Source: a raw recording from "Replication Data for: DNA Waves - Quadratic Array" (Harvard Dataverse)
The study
Cell-free polymer physics, with no cells or enzymes. Solutions of purified, fluorescently stained DNA are driven by pressure through a square array of micropillars and filmed. DNA length, concentration, buffer and pressure vary between recordings, to see how the solution behaves as it flows through the array.

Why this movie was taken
It is one condition of that series and was not chosen for what it shows, so it may be uneventful. 10 kbp DNA, 422 ng/µL, in 5x TE with beta-mercaptoethanol (inferred 3%), at a nominal 200 mbar; when pressure was switched on or off is unknown. Single widefield fluorescence view, 10x, mid-array (inferred). Grey is DNA-bound dye (YOYO-1); brightness roughly follows local DNA amount and illumination. The dark lattice is fixed pillars, pitch about 18 µm; walls are also dark. Single molecules are not resolved. About 1.60 µm/pixel (inferred). 225 consecutive raw frames, 21.0 ms apart, exposure 19 ms, covering 27.62 to 32.33 s of a 60 s recording. Flow direction along the channel is not recorded, and fluid can pass several pillars between frames. One fixed contrast, gamma 0.8; brightness is not comparable with other movies.

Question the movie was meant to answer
At this DNA length, concentration and pressure, is the DNA fluorescence between the pillars uniform or uneven, and does its distribution change over time?

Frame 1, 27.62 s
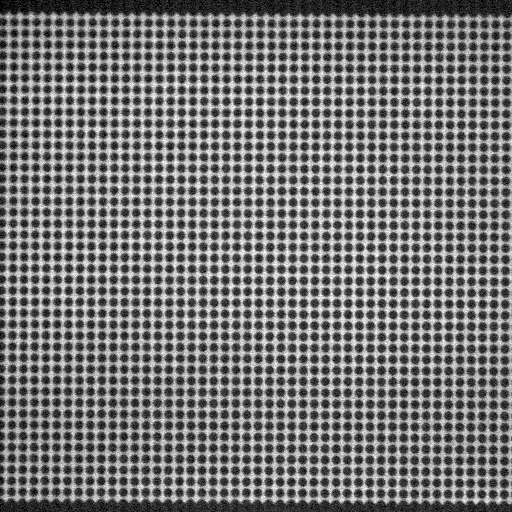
The system is a crowded solution of short DNA coils pushed through a bed of fixed pillars. Each 10 kbp molecule has a contour length of about 3.4 µm, but thermal motion folds it into a coil a few tenths of a micrometre in radius, far smaller than the 18 µm pitch. By my estimate, 422 ng/µL is several times the concentration at which such coils begin to overlap, so neighbours interpenetrate, though probably with little entanglement. The 5x TE salt screens the backbone charge, and beta-mercaptoethanol limits dye photodamage.

Flow around pillars shears and stretches coils, while entropy recoils them. If stretching outpaces relaxation, elastic stress can build up; in longer DNA, such flows can become unstable and redistribute molecules into uneven patterns. This recording probes whether that happens with short chains, which relax quickly.

At this moment the DNA appears evenly distributed: YOYO-1 signal fills every gap from wall to wall, with no distinct bands, depleted zones or aggregates. The brighter spots where four pillars meet probably reflect wider openings and optical blur rather than DNA accumulation, and fine grain is consistent with camera noise. Because a uniform solution carries no visible tracer, this single frame cannot show whether it is flowing.

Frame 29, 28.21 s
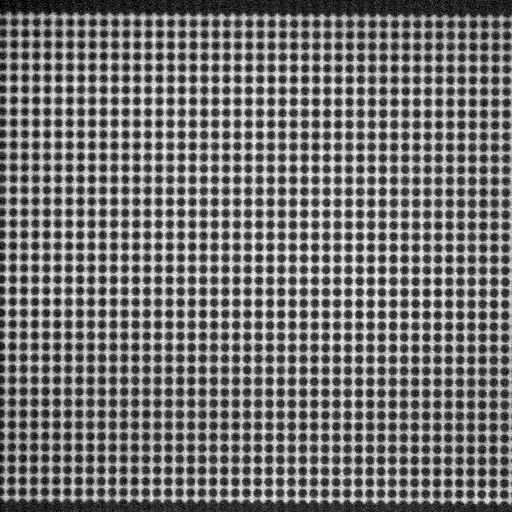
The DNA solution stayed evenly distributed over these 0.6 s: YOYO-1 signal still fills the gaps from wall to wall, and no band, depleted lane or cluster forms, travels or persists beyond frame-to-frame noise.

That steadiness is informative because the interval is long for the molecules. A dilute 10 kbp coil should relax within several milliseconds, by my estimate, but crowding can slow this a lot: 48.5 kbp DNA at about four times overlap took 1.43 s [PMC10893274], which scales to perhaps tens of milliseconds for these shorter chains. Each chain has still had time to forget its shape several times over. Diffusion, however, should need minutes to erase a concentration band one pillar spacing wide, and longer for wider bands. The uniformity therefore probably means that such bands are not being produced here, rather than that they form and quickly fade. Either the chains store too little elastic stress, or the flow is weak or stopped; these frames cannot separate the two. Fluctuations that are faint, or fast enough to blur within one exposure, could also be missed.

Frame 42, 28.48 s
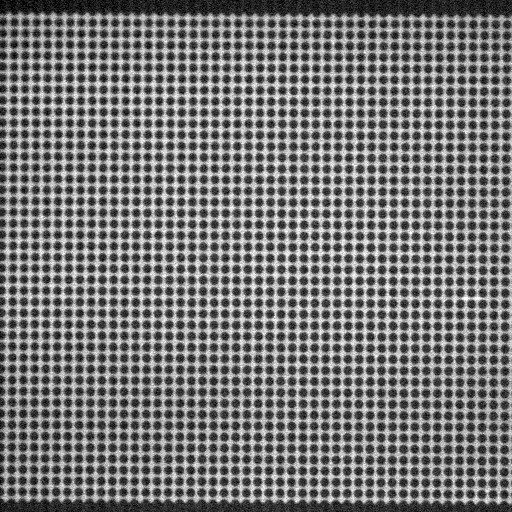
The DNA solution is flowing rather than stopped: a single bright streak, about two pillar spacings long, has entered an open lane between pillar rows. It reached one end of the view in the previous frame and has already moved inward, parallel to the walls. At roughly 38 µm it is more than ten times the contour length of a 10 kbp molecule, so it cannot be one chain. The likeliest source is a rare dye-rich clump or stained particle smeared by its own motion during the 19 ms exposure, which would imply about 2 mm/s along the lane. A long stretched aggregate is an alternative. Fainter evidence agrees: a streak barely above the grain, visible only by following it through many frames, crossed a lane nearer one wall the same way from about 28.1 to 28.5 s, at about 2.4 mm/s.

If such speeds are typical, shear rates across the narrow gaps would be hundreds per second, enough to deform coils that relax in milliseconds or slower. This rules against the stopped flow I allowed earlier. Elsewhere, YOYO-1 signal remains even and no concentration bands form, so this flow does not visibly redistribute the bulk DNA.

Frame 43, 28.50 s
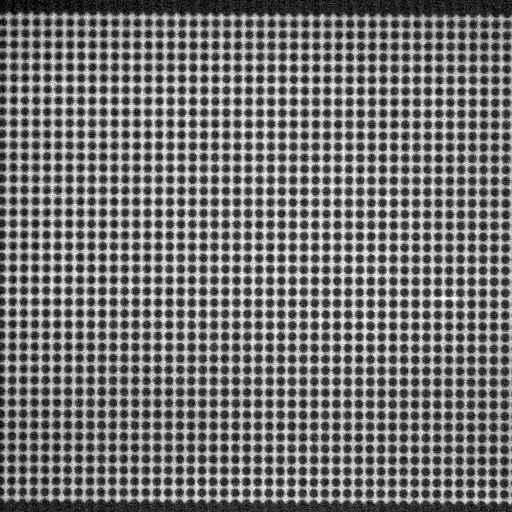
The DNA solution is flowing along the channel: the bright clump moved two to three pillar spacings in 21 ms, away from the nearer end of the view and toward its middle, which implies about 2 mm/s. Its streak is again nearly as long as that displacement, and the two streaks lie almost end to end. A compact clump smeared during each exposure would produce exactly this. A truly long aggregate would smear to about twice that length, so that alternative is now much weaker.

The clump stays in one lane, so flow along this short path looks straight, though one bright tracer cannot show whether other lanes are steady or equally fast. At this speed, fluid passes a pillar about every 9 ms, probably less than the chains' relaxation time in this crowd, so coils may not fully recoil between pillars. Even so, the surrounding YOYO-1 signal remains uniform, so any stretching is not visibly redistributing the DNA.

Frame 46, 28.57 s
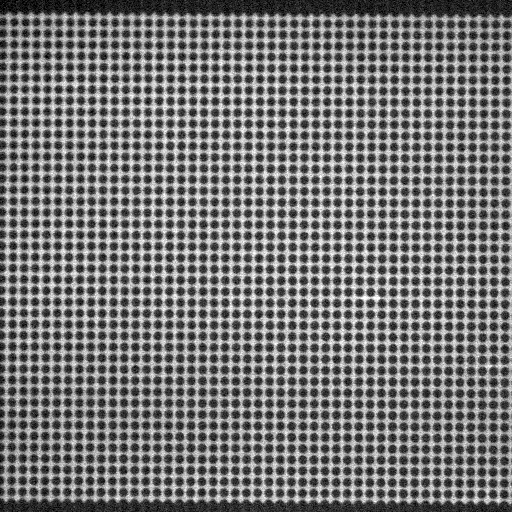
The DNA solution is flowing steadily along this lane: the bright clump passed about seven more pillar spacings, roughly 125 µm in 63 ms, in nearly equal steps of 2.1 to 2.5 spacings per frame. That is again about 2 mm/s, with no stall, surge or sideways hop. Its streak stays about as long as each step, so the clump is not visibly being drawn out or torn apart. In the last of these frames a second, fainter streak enters at the same end of the view, six lanes away.

An elastically unstable flow would be expected to make speeds fluctuate and divert fluid between lanes, so this straight, even track favours laminar flow here, although one track cannot speak for the whole array and motion within each exposure is averaged. The clump may ride near the fast centre of its lane, while fluid nearer the pillars must move more slowly. Bulk YOYO-1 signal remains even, with no trail or band behind the clump.

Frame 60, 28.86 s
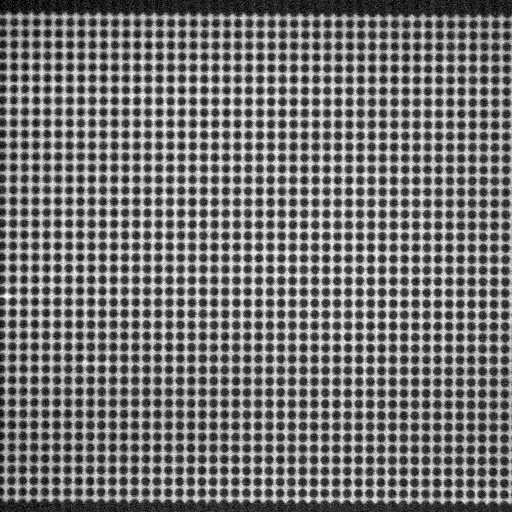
The DNA solution keeps flowing steadily in the same direction. The bright clump crossed another 30 or so pillar spacings and reached the downstream edge of the view in about 0.29 s, averaging roughly 2 mm/s. It never visibly stalled or changed lanes, and its streak did not lengthen, so repeated squeezing between pillars neither trapped it nor visibly drew it out.

A fainter streak, probably a second clump, now travels six lanes away. It moves the same way at a similar or slightly higher speed, about 2.5 spacings per frame, and also stays in its lane. This weakens my earlier reservation that the motion might be peculiar to one path: at least two lanes share a straight flow, as expected when one pressure gradient drives them all.

Chains may still be deformed between pillars, but any elastic stress is not visibly diverting either tracer or building bands in the surrounding YOYO-1 signal. Two tracers still sample few of the lanes.

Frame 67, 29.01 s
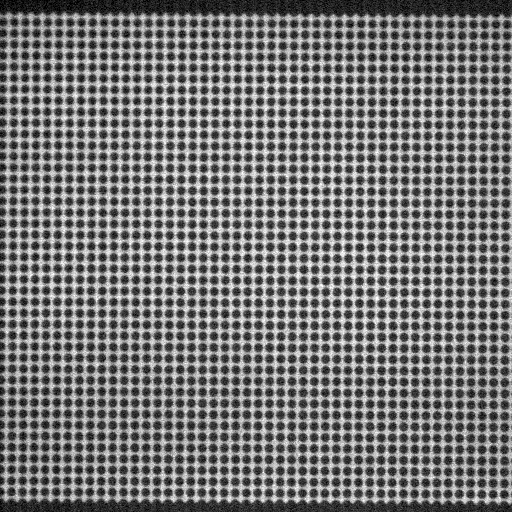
The DNA solution is still being carried downstream, and the material replacing it is just as even. The first clump is gone, and the fainter one keeps to its lane, advancing about 2.5 pillar spacings per frame (about 2.2 mm/s) until it too leaves across the downstream edge at about 28.93 s, without fading on the way. It crossed the whole view without stalling or being visibly drawn out, as the first clump did. No clear tracer remains in the last four frames, so they do not show the flow plainly, though nothing suggests it stopped.

At this speed, fluid in a fast lane crosses the whole view in roughly 0.4 s, so the DNA there has probably been replaced more than once since the first clump appeared. A drifting band would leave by being swept out long before diffusion could erase it, yet it should stay in view for many frames. None is seen in the YOYO-1 signal, so strong bands are probably neither forming here nor arriving from upstream.

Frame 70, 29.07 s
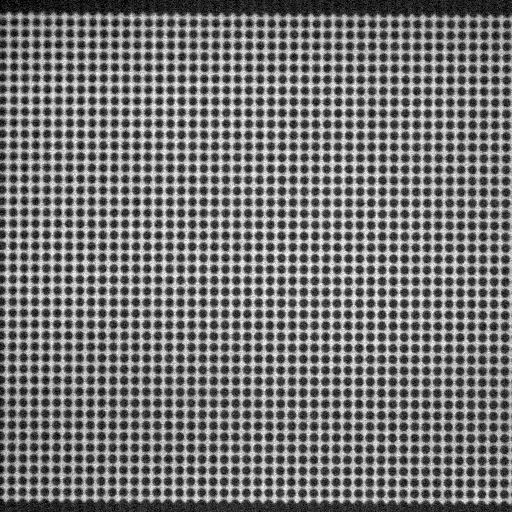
The DNA solution did not visibly change over these 63 ms: YOYO-1 signal still fills the gaps evenly, and the fine grain differs from frame to frame without any clear patch or streak that can be followed downstream.

No clear tracer crosses the view, so flow is not plainly shown here. If it continues near 2 mm/s, DNA in the fast lanes passed about seven more pillars, with chains probably being deformed and only partly recoiling at each one. Around the average pillar the signal is not perfectly even: the sheltered gap between successive pillars along a lane is about 8% brighter than the throat between side-by-side pillars, and this does not change with time. A slight, steady DNA surplus in the slow gaps could cause it, but so could chains lining up in the throats, which would alter how the dye absorbs and emits, or simply focus. The upstream and downstream sides of the pillars look nearly alike, so there is no clear wake. Faint unevenness drifting past several pillars per exposure would be blurred away.

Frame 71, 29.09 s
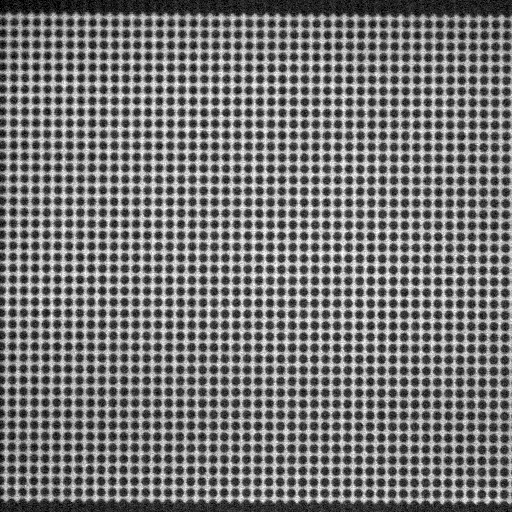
The DNA solution did not visibly change over this single 21 ms step. YOYO-1 signal still fills the gaps evenly around the pillars, and the only differences are fine grain that keeps no shape from one frame to the next, as camera noise would.

No tracer is in view, so flow is inferred from the earlier clumps. If it continues near 2 mm/s, chains in the fast lanes passed two or three more pillars, while those close to pillar surfaces moved much less. DNA held back or depleted beside the pillars could therefore persist across both frames, yet no pillar shows a new bright rim or dark wake. That argues against strong local build-up, although a layer thinner than the roughly micrometre-scale optical blur would be missed. One step this short adds little else to the case for a uniform solution.

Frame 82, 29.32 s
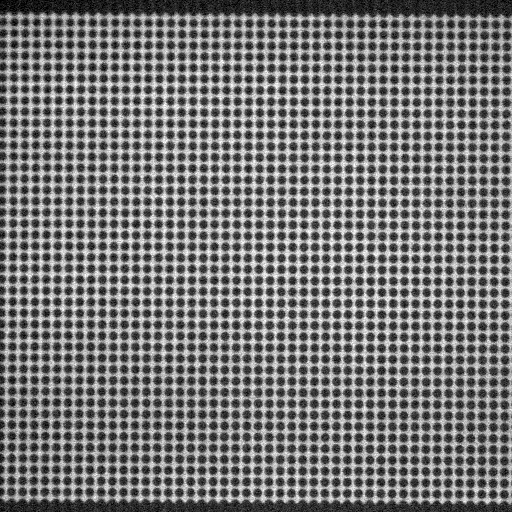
The DNA solution is still flowing, and its distribution did not visibly change over these 0.23 s. YOYO-1 signal stays even from wall to wall, with no band or dark lane that can be followed through successive frames. A very faint streak, barely above the grain in any one frame, enters at about 29.22 s in a lane five away from the first clump's and moves downstream at about 2.4 mm/s, so flow continues here, slightly faster than the bright clumps travelled.

At 2 mm/s or a little more, DNA in the fast lanes advanced about 25 to 30 pillar spacings, over half the view. Material now in the downstream half has passed that many more pillars than it had at the start, yet it looks as even as the material that entered behind it. Repeated deformation is therefore not visibly building unevenness along this path. Probably these short chains stay partly stretched from pillar to pillar but carry too little elastic stress to reorganise the flow, although these frames measure neither stretching nor stress, and weak or fast fluctuations could still be hidden.

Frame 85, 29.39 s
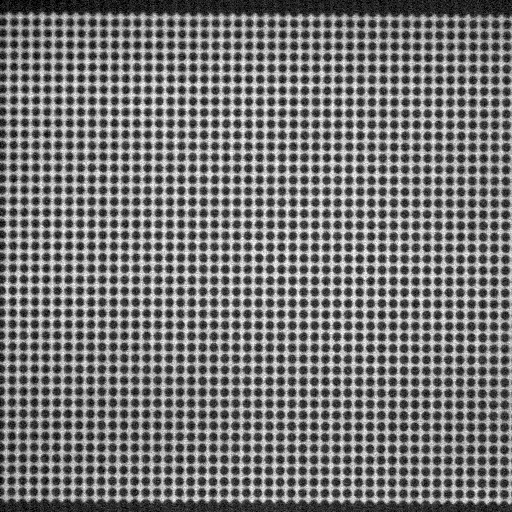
The DNA solution did not visibly change over these 63 ms. YOYO-1 signal stays even around the pillars and up to both walls, while the very faint streak continues along its lane toward the downstream half at about 2.4 mm/s, showing that the solution is still moving.

The scarcity of clear tracers is itself informative. If the flow has held near 2 mm/s, the fast lanes have refilled about four times since the movie began, yet only two clumps were bright enough to follow easily, and the others are close to the limit of detection. The DNA is therefore probably well dispersed, with few large aggregates, and passage through the array is not visibly making more of them. Clumps too small or dim to stand out from the crowded background could still be common, so this limits large aggregates only.

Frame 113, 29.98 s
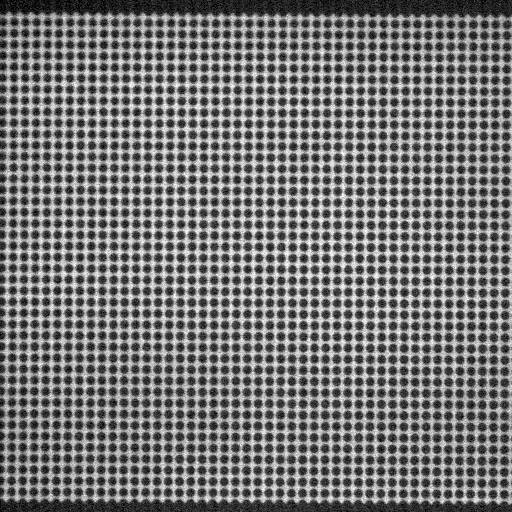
The DNA solution keeps flowing, and its distribution did not visibly change over these 0.59 s. YOYO-1 signal keeps the same even spread between the pillars and up to both walls. The very faint streak leaves downstream at about 29.56 s, and another, fainter still, crosses a lane nearer one wall from about 29.49 to 29.82 s, in the same direction at about 2.5 mm/s.

This interval is longer than the roughly 0.4 s transit of a fast lane, so the DNA in such lanes has been fully replaced by material that looks the same. Slower DNA near pillar surfaces has also had more time to collect than in the shorter intervals, yet the balance of brightness between throats and sheltered gaps stays fixed, no rims brighten and no gaps darken. Visible adsorption, clogging or growing depletion is therefore unlikely on this timescale. The short chains probably store too little stress to form collective patterns, though an even signal cannot reveal their stretching, and faint or fast unevenness could still be missed.

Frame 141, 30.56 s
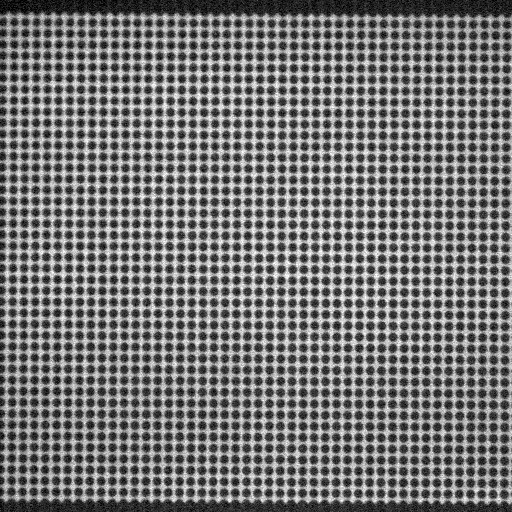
The DNA solution did not visibly change over these 0.59 s. YOYO-1 signal remains even between the pillars and up to both walls, with no band that persists or moves downstream.

No clear tracer crosses, but the faint grain as a whole keeps a slight tendency to repeat itself further downstream in the next frame, at about the speed of the earlier streaks, so the solution is probably still flowing. Overall brightness also holds steady. That would fit fresh DNA continually replacing illuminated DNA, but dye in a stopped solution might bleach too little to notice in this time, especially with beta-mercaptoethanol present, so brightness alone does not settle the matter.

In flow, a pattern grows with the number of pillars passed rather than with time watched: each parcel of DNA is in view for less than half a second. Waves in longer, 48.5 kbp DNA needed about 50 pillar rows to develop in a similar square array [PMC10893274], roughly the length of this view. If this view is mid-array, the DNA has already passed many rows before entering, yet it still arrives even. Slow change over the whole 60 s recording, or faint unevenness, remains possible.

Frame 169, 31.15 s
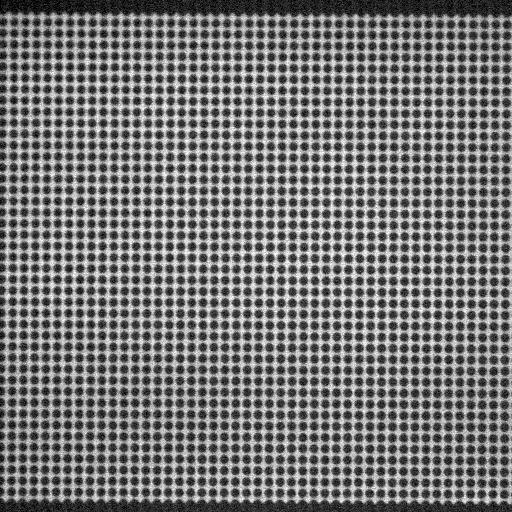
The DNA solution is still flowing, and its distribution did not visibly change over these 0.59 s. A faint streak enters at about 30.93 s, four lanes from the path of the first bright clump, and moves downstream in its lane at about 2.4 mm/s. It is too dim to see easily in one frame but unmistakable when followed through many. The rest of the YOYO-1 signal stays even through the array.

The lanes beside the walls are roughly 12 to 16% dimmer than those in mid-channel, but the decline is gradual over many lanes and does not change. In other flows, sheared polymers can migrate away from solid surfaces and leave a DNA-poor layer; no sharp layer of that kind is seen here. For coils this small it would probably be thinner than the optical blur, so its absence does not rule out slight migration. This shading, like that toward the ends of the view, keeps its place and is more likely uneven illumination than a concentration gradient. Over the 3.5 s watched so far, the short chains have formed no visible pattern, either across the channel or along it.

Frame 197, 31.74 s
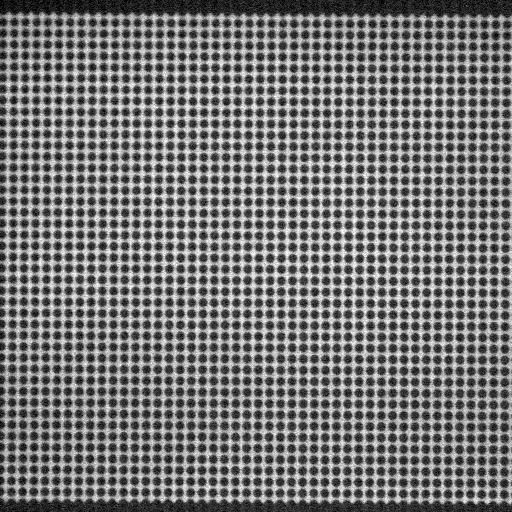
The DNA solution did not visibly change over these 0.59 s. YOYO-1 signal remains even between the pillars and up to both walls. The faint streak from the last interval finishes its crossing at about 31.27 s, still in its lane and at the same speed, so flow is seen here too; a possible further streak follows near one wall but is close to the limit of detection.

Steady flow past a pillar every several milliseconds probably leaves the chains partly stretched, yet storing too little stress to reorganise the flow. Even fully extended, a 10 kbp molecule spans only about a fifth of a pillar spacing, and short, weakly entangled chains probably add only modest elasticity. Uniform signal also cannot exclude fluctuations in speed that leave DNA concentration unchanged. It shows only that the flow is not visibly sorting the DNA into bands.

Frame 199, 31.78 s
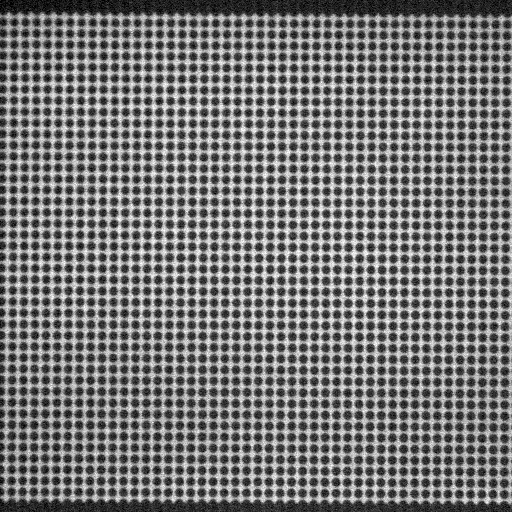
The DNA solution did not visibly change over these 42 ms: YOYO-1 signal stays even between the pillars, and only the grain differs, with no clump or band that can be followed downstream.

No clear tracer crosses, so flow is still inferred. If it continues near 2 mm/s, DNA in the fast lanes advanced four to five pillar spacings, too little to renew the view. Motion during each exposure would blur unevenness mainly along the lanes, while differences between neighbouring lanes should largely survive. The lanes remain similarly bright, so the solution is not visibly being sorted into DNA-rich and DNA-poor lanes, a conclusion that depends less on blur than the absence of small moving patches does. The short, probably weakly entangled chains may still be deforming around each pillar without shifting concentration from lane to lane.

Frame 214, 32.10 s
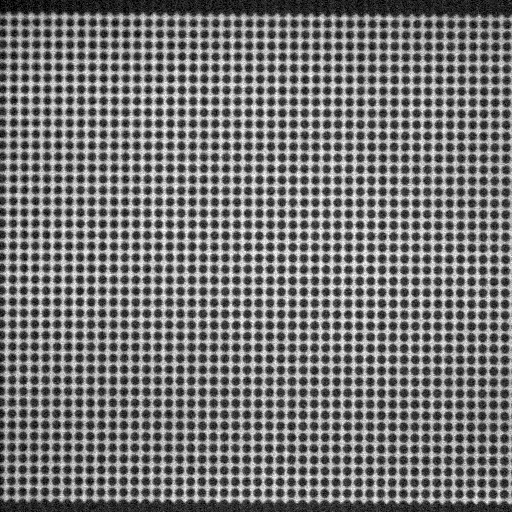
The DNA solution did not visibly change over these 0.32 s. YOYO-1 signal stays even from lane to lane and up to both walls, and the remaining differences are grain that does not persist or move downstream. No clear tracer crosses, so flow is inferred here from the streaks seen earlier.

If it continues near 2 mm/s, DNA in the fast lanes advanced about 35 pillar spacings, most of the view. By my estimate, a 10 kbp coil diffuses at about 1 µm²/s in dilute solution and probably more slowly here, so during that trip it would wander sideways by less than 1 µm, and diffusing across one pitch would take minutes. Diffusion therefore cannot be evening out neighbouring lanes within the view: the DNA probably arrives uniform, and its passage through these pillars does not visibly unmix it.

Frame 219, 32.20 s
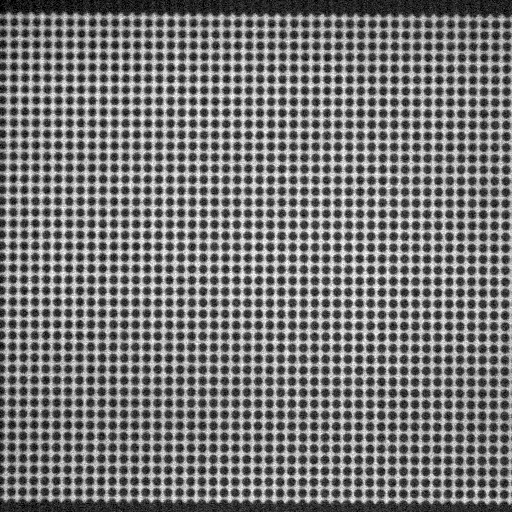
The DNA solution did not visibly change over these 105 ms. YOYO-1 signal stays even between the pillars, and the remaining differences are grain that neither lasts nor moves downstream. No clear tracer crosses, so flow is still inferred; near 2 mm/s, DNA in the fast lanes would have passed about 12 more pillars, roughly a quarter of the view.

My last note judged mixing by how a single coil wanders, but in a crowded solution concentration differences relax by collective diffusion, as osmotic pressure pushes overlapping chains apart. That is probably somewhat faster, perhaps a few µm²/s, yet it would still spread DNA only a micrometre or two while crossing the view, so the conclusion holds: evenness across lanes is not being made here. The same osmotic resistance probably helps keep the solution uniform by making DNA costly to concentrate, though elastic stress in longer chains might overcome it.

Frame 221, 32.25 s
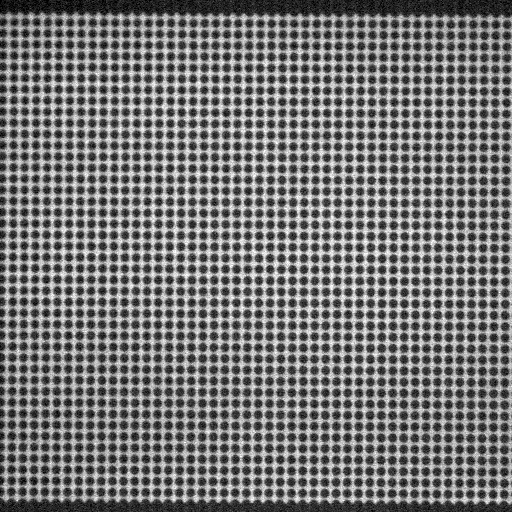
The DNA solution did not visibly change over these 42 ms. YOYO-1 signal stays even between the pillars and up to both walls, and the remaining differences are grain that does not persist or move along a lane. No clear tracer crosses, so flow is still inferred; near 2 mm/s, DNA in the fast lanes would have passed four or five more pillars, too few to renew the view.

One limit applies to all these notes: widefield fluorescence adds up dye through much of the channel's depth. The evenness therefore describes the total DNA above each point. Chains could still be shifting between the slow fluid near the floor and roof and the faster fluid at mid-depth without changing that total. What these frames continue to show is that the short chains are not being visibly gathered sideways or along the flow.

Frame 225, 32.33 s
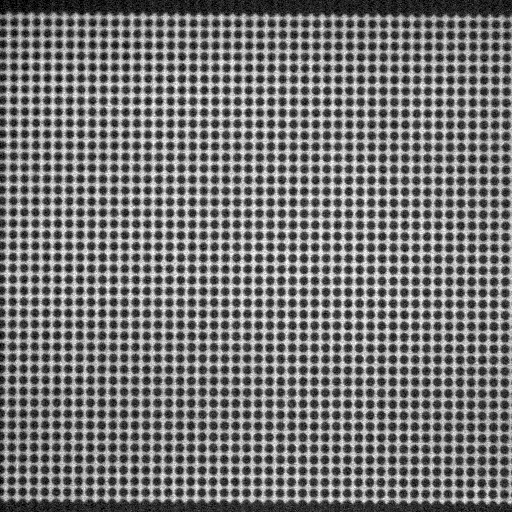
The DNA solution did not visibly change over this last 84 ms: YOYO-1 signal stays even between the pillars and up to both walls, and the differences are grain that neither persists nor travels along a lane. No clear tracer crosses, so flow is inferred; near 2 mm/s, DNA in the fast lanes passed about nine more pillars.

Across the whole 4.7 s, DNA fluorescence was uniform apart from the fixed pattern of pillars and illumination, and its distribution did not visibly change: a drifting band only 2 to 3% brighter than its surroundings and several pillars wide should have stood out. Two clumps showed straight, steady flow early on, and fainter streaks show that it continued at 2 to 2.5 mm/s until at least 31.27 s, about a second ago. The simplest account is that the short, overlapping chains deform around pillars yet store too little elastic stress, against osmotic resistance, to gather into bands. That mechanism remains a guess, since stretching and stress were not measured, and faint, fast or depth-dependent unevenness could have gone unseen.

